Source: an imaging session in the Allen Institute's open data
# When the eye moves, V1 treats an old picture as new

A mouse is paid in water for noticing when a flashing picture changes. Its primary visual cortex (V1) seems well suited to the job, because few cells answer a repeated picture and many more answer a new one. Yet in this session a flash with nothing new in it could recruit more V1 cells than a real change did. The mouse had a habit of flicking its eye sideways as it finished a drink. The same picture then fell on a different patch of retina, and V1 answered it afresh.

The opposite mismatch occurred too. One of the eight pictures drove the cortex clearly and recognisably, and the mouse let it pass 18 times out of 19. Together these two quirks show what the cortical "change signal" probably is, and why its size alone does not explain what the animal does.

## The circuit and the experiment

V1 receives the retinal image through the thalamus and passes it to neighbouring areas, among them the lateromedial area (LM), whose cells generally pool over more of the visual field. Excitatory neurons of both areas were imaged together with the calcium indicator GCaMP6f, about 11 times a second, in one 16-week-old male mouse, head-fixed but free to run. There were 542 cells in V1 and 234 in LM, at four depths in each. The planes near 90 and 180 µm lie roughly in layer 2/3, those near 285 µm around layer 4, and those near 365 µm around the top of layer 5.

For an hour, photographs flashed for 250 ms every 750 ms. One picture repeated until another replaced it, and a prompt lick then earned water. Occasionally a flash was omitted. This was the animal's third session with these eight pictures, after training on others. It worked for 35 minutes, running at about 30 cm/s and reporting 103 of 156 changes, against licks at 3 of 23 sham changes. Then it quit and reported none of the remaining 146. Numbers refer to the working period unless stated otherwise.

Below, a cell "fires" when it produces a detectable calcium event within about 0.4 s of flash onset. Such events favour bursts and miss many single spikes. A stricter measure, which counts only large rises after removing the glow shared with surrounding tissue, serves as a check.

## A sparse code with a short memory

The median cell produced 1.5 events a minute, and a repeated picture made about 11 of the 776 cells fire. Only 15 cells fired on more than half the repeats of their best picture. Those few could be remarkably dependable: one superficial LM neuron fired on all 143 undisturbed repeats of one picture and on none of 977 repeats of the others. The 20 most informative cells identified the picture on 99% of held-out flashes, where 20 random cells managed 38%. The rest still carried the message collectively, since graded signals identified 96% of flashes with the best tenth of cells removed.

The previous flash largely set how many cells took part. A repeat recruited 1.4% of V1 cells and a change 3.7%; in LM the figures were 1.7% and 3.4%. One presentation used up the surplus. On missed changes, where no drinking intervened, V1 fell from 2.6% to 1.2% by the very next flash. One omitted flash allowed partial recovery, to 2.2%. The omission itself excited only about 15 cells, most of which were already creeping upward in the ordinary gaps.

This is the familiar pattern of stimulus-specific adaptation. Earlier work on this task showed that a network with synapses that weaken with use and recover over seconds reproduces it (Hu and colleagues, 2021, PMC8480767). On that account the cortex needs no stored copy of the last picture. Whatever pathways were just used are tired, and anything that reaches rested pathways stands out.

## Drinking hushes both areas

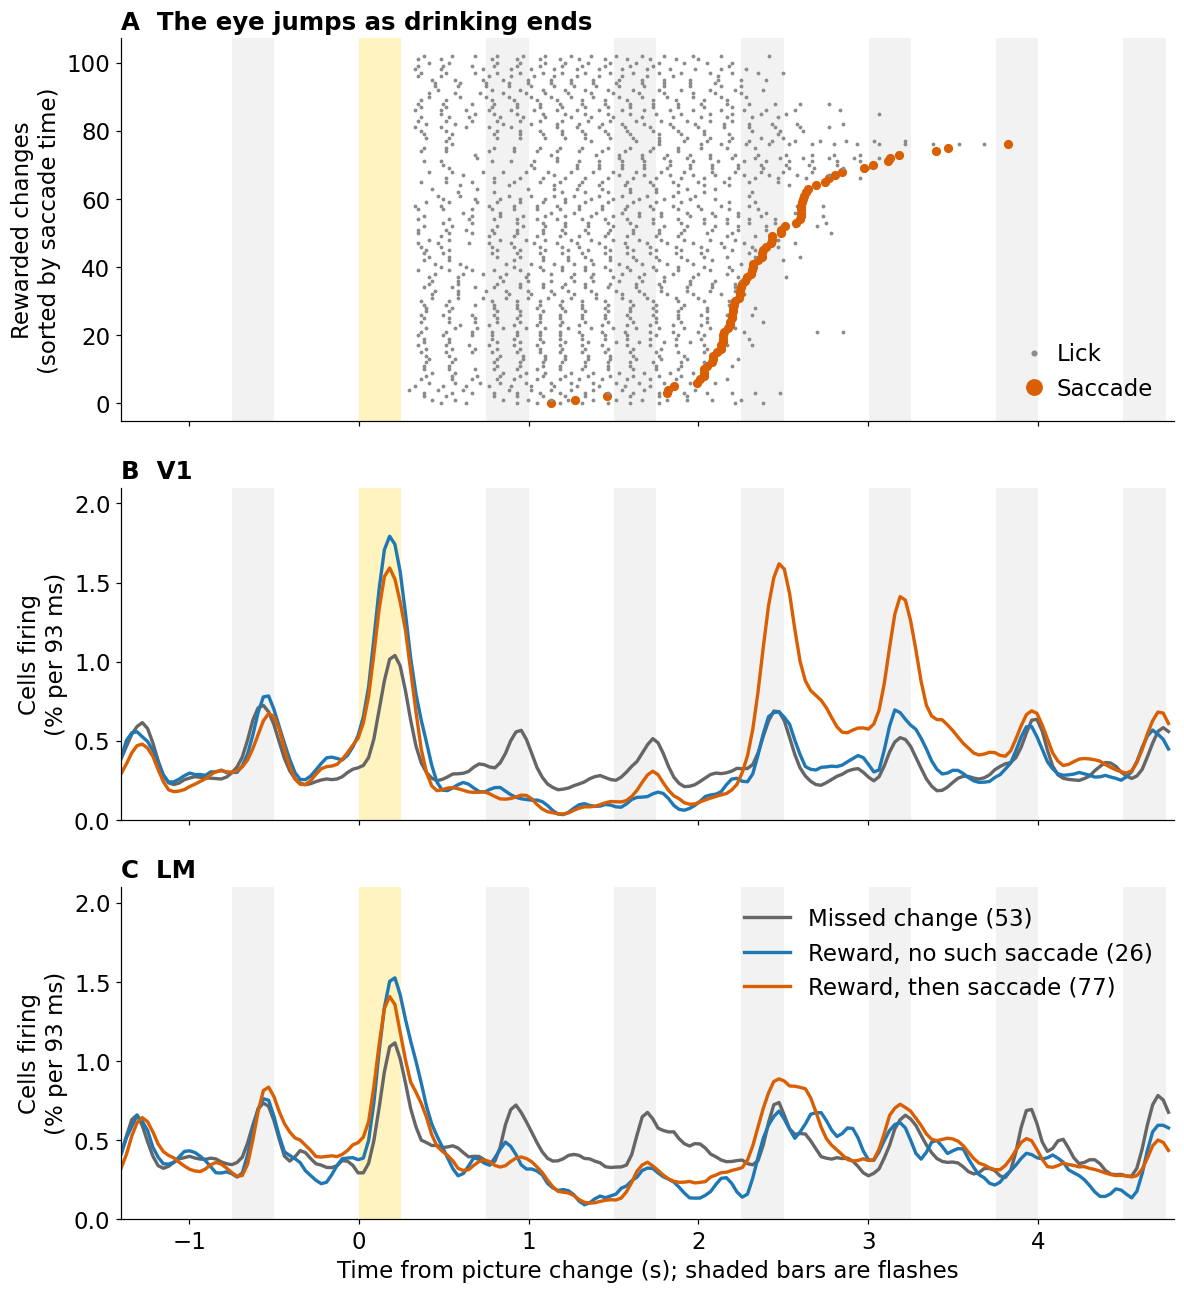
A rewarded change set off a stereotyped sequence. The first lick came at about 0.4 s, the mouse stopped running, and it licked some 14 times (panel A). During the two flashes that fell within the drink, only 0.55% of V1 cells fired, compared with 1.2% at the same moments after a missed change (panel B). LM fell from 2.0% to 1.1% (panel C). The stricter measure also showed a halving in both areas.

In V1, stopping accounts for only part of this. When the mouse paused at other times, or sat still later in the session, about 1.0% of V1 cells fired. LM, by contrast, was about as quiet during that later stillness as during a drink. Not all cells fell silent. One deep LM neuron fired during 66% of drinks and after only 2% of missed changes.

A plausible mechanism is that the extra drive which accompanies running is withdrawn while a signal tied to consumption adds suppression. That is a guess. Water, sustained licking and a slight narrowing of the pupil always came together here, and a small vertical shift of the brain during licking cannot be wholly excluded.

## An eye movement makes the old picture new

The drink usually ended with a saccade, a rapid jump of the eye. After 77 of 103 rewarded changes the eye jumped sideways, in the same direction each time, by about a quarter of the pupil's width. The jump came a median 2.3 s after the change and just 0.02 s after the last lick. In 60 cases the eye jumped back, typically 0.7 s later. Only 9 of 53 missed changes were followed by such a movement.

Because the habit sometimes lapsed, it provides a natural experiment. At the third repeat after a rewarded change, 1.7% of V1 cells fired if the eye had stayed put (44 trials). If it had just moved, 7.6% fired (27 trials), well above the 4.2% recruited by rewarded changes themselves. The stricter measure gave the same order: 0.8% with a steady eye, 2.3% after a saccade and 1.4% for the change. Sideways brain motion was nearly identical in the two sets of trials, and picture, running speed, pupil size and time in the session did not explain the difference (p < 0.001). Reward was not required. Saccades during ordinary running raised recruitment from 1.4% to 2.5%.

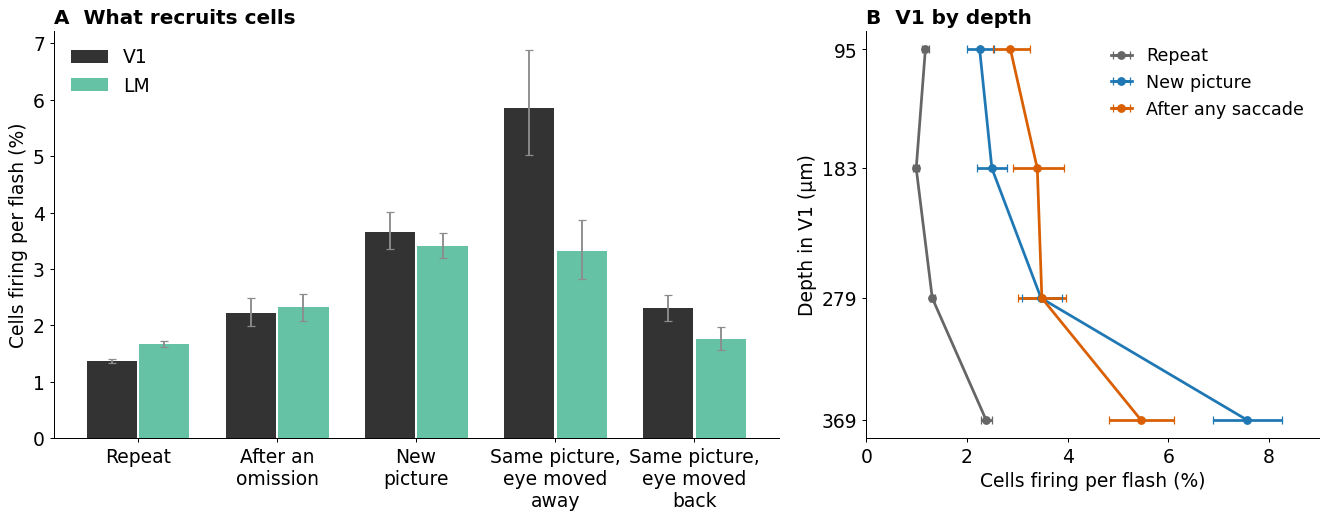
Several features suggest that the burst is mostly vision, delivered through rested pathways (panel A; error bars are 95% intervals). First, most of it waited for the picture. A saccade early in the grey gap added about 0.7% of V1 cells during the gap, and about 2% once the next flash arrived. Second, it involved a different cast of cells. On ordinary repeats, 47% of V1 events came from cells that preferred the picture on show, but with the eye displaced only 26% did. The displaced pattern was nonetheless specific to each picture, more so than in any of 1,000 shuffles.

Third, it depended on where the eye had recently been. A jump away from the usual gaze recruited 5.9% of V1 cells, ranging from 3.7% for small jumps to 8.7% for the largest. A jump back recruited about 2.3% whatever its size, almost exactly the response after an omitted flash. That is what adaptation predicts, because for the cells serving the usual gaze a brief look away amounts to a skipped flash. Finally, the burst itself adapted. On 18 occasions when the eye stayed displaced for a second flash, recruitment fell from 4.4% to 2.6%.

Adaptation may not be the whole story. Saccades in front of a plain grey screen also doubled V1 firing, from 1.1% to 2.3%, although the screen's edges would still have moved on the retina. Other work has shown that the pulvinar nucleus of the thalamus sends V1 a non-visual signal specific to saccade direction (PMC9534749). Outward and return jumps here mostly had opposite directions, so that input could contribute to their difference, as could unmeasured movements of the face or body. The simplest reading remains that the memory of the last flash, whether held in V1 or earlier in the pathway, is tied to position on the retina. V1 marks what is new to its inputs, whether the world moved or the eye did.

## Upper V1 is misled most, deep LM least

The parts of the circuit were not equally susceptible. Averaged over 159 flashes that followed a saccade in either direction, the extra recruitment in V1 was 101% of that caused by a real change (95% interval 79–126%). In LM it was only 37% (22–53%), and under the stricter measure LM barely reacted. LM was not immune, however. Outward jumps alone recruited about as many of its cells as a change did, while return jumps added almost nothing (panel A above).

Within V1 the balance shifted with depth (panel B above). In the two upper planes a saccade had 1.6 times the effect of a change. In the deepest plane it had 0.6 times the effect. Those deep cells were also the most responsive to real changes, with 7.6% firing against 2.4% for repeats. LM varied too, from 0.85 times the effect of a change at 181 µm to no detectable effect in its deepest plane of 25 cells.

Receptive field size offers a possible explanation. A small shift hands a cell with a small field an entirely different piece of the picture, whereas a cell that pools widely keeps much of its already adapted input. Receptive fields were not measured, however, and one result cautions against calling LM indifferent to position. With the eye well displaced, identification of the picture from the response to each flash dropped from 95% to 68% in LM, much as it dropped from 99% to 73% in V1. LM's total activity was steadier across eye movements, but its pattern was not.

## The cortex registers a picture that the mouse ignores

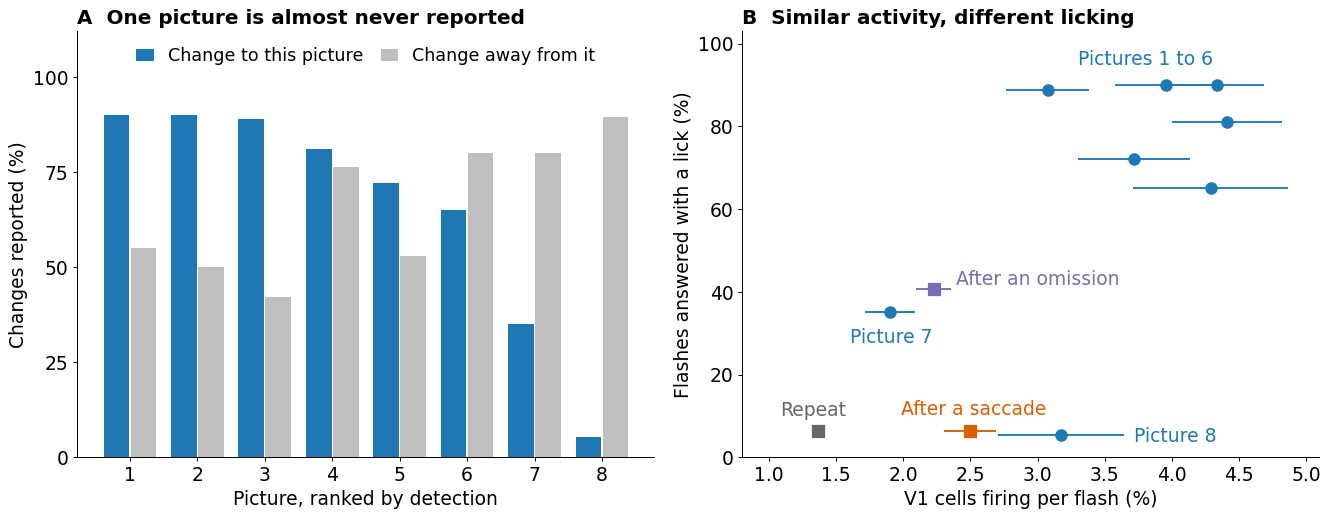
The mouse reported changes to six of the pictures 65–90% of the time, and to a seventh 35% of the time. It reported the first scored change to the eighth and then missed it 18 times running (panel A). It could evidently tell that picture from the others, since it reported 17 of 19 changes away from it. Lopsided detection is known in this task, and adapting networks partly reproduce it (PMC8480767). A weak cortical response would be the natural explanation.

That explanation fits the seventh picture, which recruited only 1.9% of V1 cells, the fewest of any. It fails for the eighth. Changes to it recruited 3.2%, about the same as a picture that was reported 89% of the time (panel B; error bars are standard errors). Even the missed presentations recruited 2.8%, nearly double that picture's repeats. After the mouse quit, when no change was rewarded, it was V1's second most effective picture. Moreover, the population identified the new picture correctly on all 53 changes missed at work, including all 18 of these.

False alarms tell a similar story. The flash after an omission recruited 2.2% of V1 cells and drew a lick 26 times out of 64. The flash after a saccade during ordinary running recruited slightly more, 2.5%, and drew a lick 3 times out of 47, the same 6% rate as any repeat. The mouse was fooled by a gap in the rhythm but not by its own eye.

The size of the response may still matter a little. Reported changes recruited more V1 cells than missed ones, 4.2% against 2.5%. But the dip during drinking lowers the baseline against which nearby events are detected, which inflates the counts on rewarded changes and probably explains why their curves rise early in the first figure. Under the stricter measure the gap narrowed to 1.5% against 1.2%, and was then uncertain once the pictures were taken into account (p = 0.06). Fluorescence just before a change did not reliably predict the outcome.

A single threshold on the summed activity of these V1 cells therefore cannot be the decision rule. One guess is that downstream circuits weight some cells more than others, with weights learned on the training pictures that happen to suit the eighth picture badly. They might also discount activity that follows a saccade, or listen to populations such as LM that are less disturbed by one. The mouse may equally rely on a part of the picture that these small patches of cortex do not see.

## The change signal outlasts the will to work

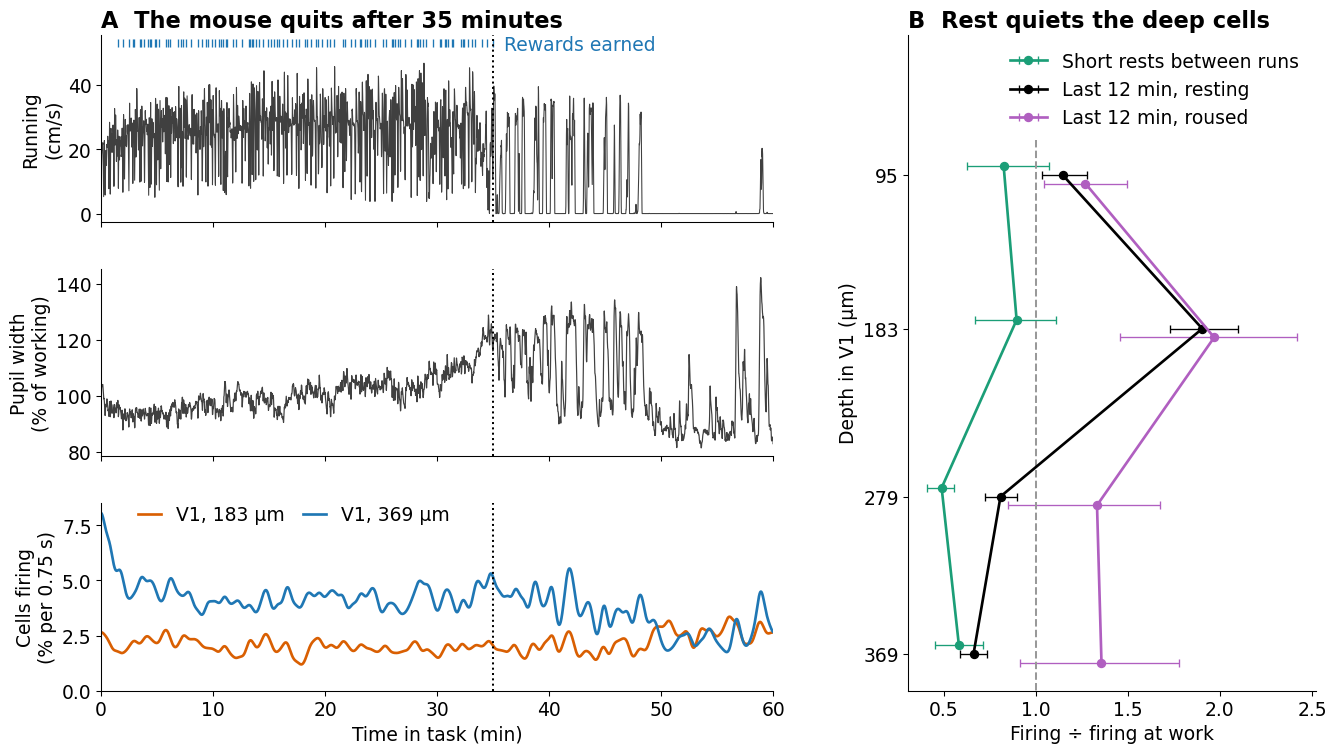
The mouse did not drift drowsily out of the task. From the first to the last five minutes of work its pupil widened by 18% (panel A), while its detection rate slipped from 81% to 59%, on too few changes to be sure of a decline. After collecting about 0.75 ml of water it stopped responding, alternated between running and standing for some 14 minutes, and then mostly sat still.

Those running bouts separate movement from engagement. Speed was nearly the same as at work, and the pupil was 25% wider. Changes recruited 3.5% of V1 cells (22 changes), against 3.7% when they had been earning water. LM was likewise unaffected, at 3.5% against 3.4%. Repeats recruited somewhat more V1 cells than before, about 1.9%, though a shifted gaze may explain part of that rise.

Standing still mattered far more than quitting. It halved V1's response to changes, to 1.9%, although that was still about twice the response to repeats. Within the period when bouts and pauses alternated, repeats recruited 0.46 times as many V1 cells during pauses as during runs (0.40–0.53), so slow drift is not the cause. Running is well known to strengthen visual responses, probably through neuromodulators acting on local inhibitory circuits, although the route is debated (PMC5030095). Here the change signal behaved like a built-in property of the visual system, amplified by running and present whether or not the animal used it.

## Rest quiets the deep layers

Rest did not turn all depths down equally. When the mouse was motionless and its pupil small, firing over the whole flash cycle in the deepest plane fell to 0.65 of its level during working repeats in V1, and to 0.55 in LM. Deep V1 cells also lost much of their locking to the stimulus. At work they fired 2.1 times as often during flashes as between them, and at rest only 1.2 times.

This decline held under the stricter measure, and it followed the animal's state rather than the clock (panel B above; error bars are 95% intervals). It appeared in short rests between runs as well as in the long rest of the last 12 minutes. It vanished when the mouse briefly roused, widening its pupil and sometimes running. A reasonable guess is that deep cells depend most on the drive that accompanies movement and arousal.

V1 cells at 183 µm behaved differently. They barely changed in the short rests, at 0.9 of their working level, but rose to 1.9 times that level in the last 12 minutes. They stayed there when the mouse roused, and LM cells at the same depth did not share the rise. Upper V1 cells also fired together more at rest. The variance in the number active per cycle was 3.3 times its mean, against 1.4 at work, where independent cells would give about 1. It was just as high, however, when the mouse stood with a wide pupil. Neither change is therefore a simple mark of low arousal. Prolonged inactivity might slowly release layer 2/3 from inhibition, but elapsed time or a slight drift of focus could equally explain the late rise.

## What this session adds

These observations come from one mouse, with one field of view per depth, and none involved manipulating the circuit. Within those limits, the excitatory population carried two kinds of information. Which cells fired said, very accurately, which picture was on the screen. How many fired depended on how fresh the retinal input was, scaled up by running and down by drinking. That second quantity serves as a change detector only while gaze and behavioural state hold steady, and even then it did not guarantee a report. The session also carries a warning: a burst in visual cortex two or three seconds after water can look like a reward signal, and here it was largely the consequence of an eye movement.

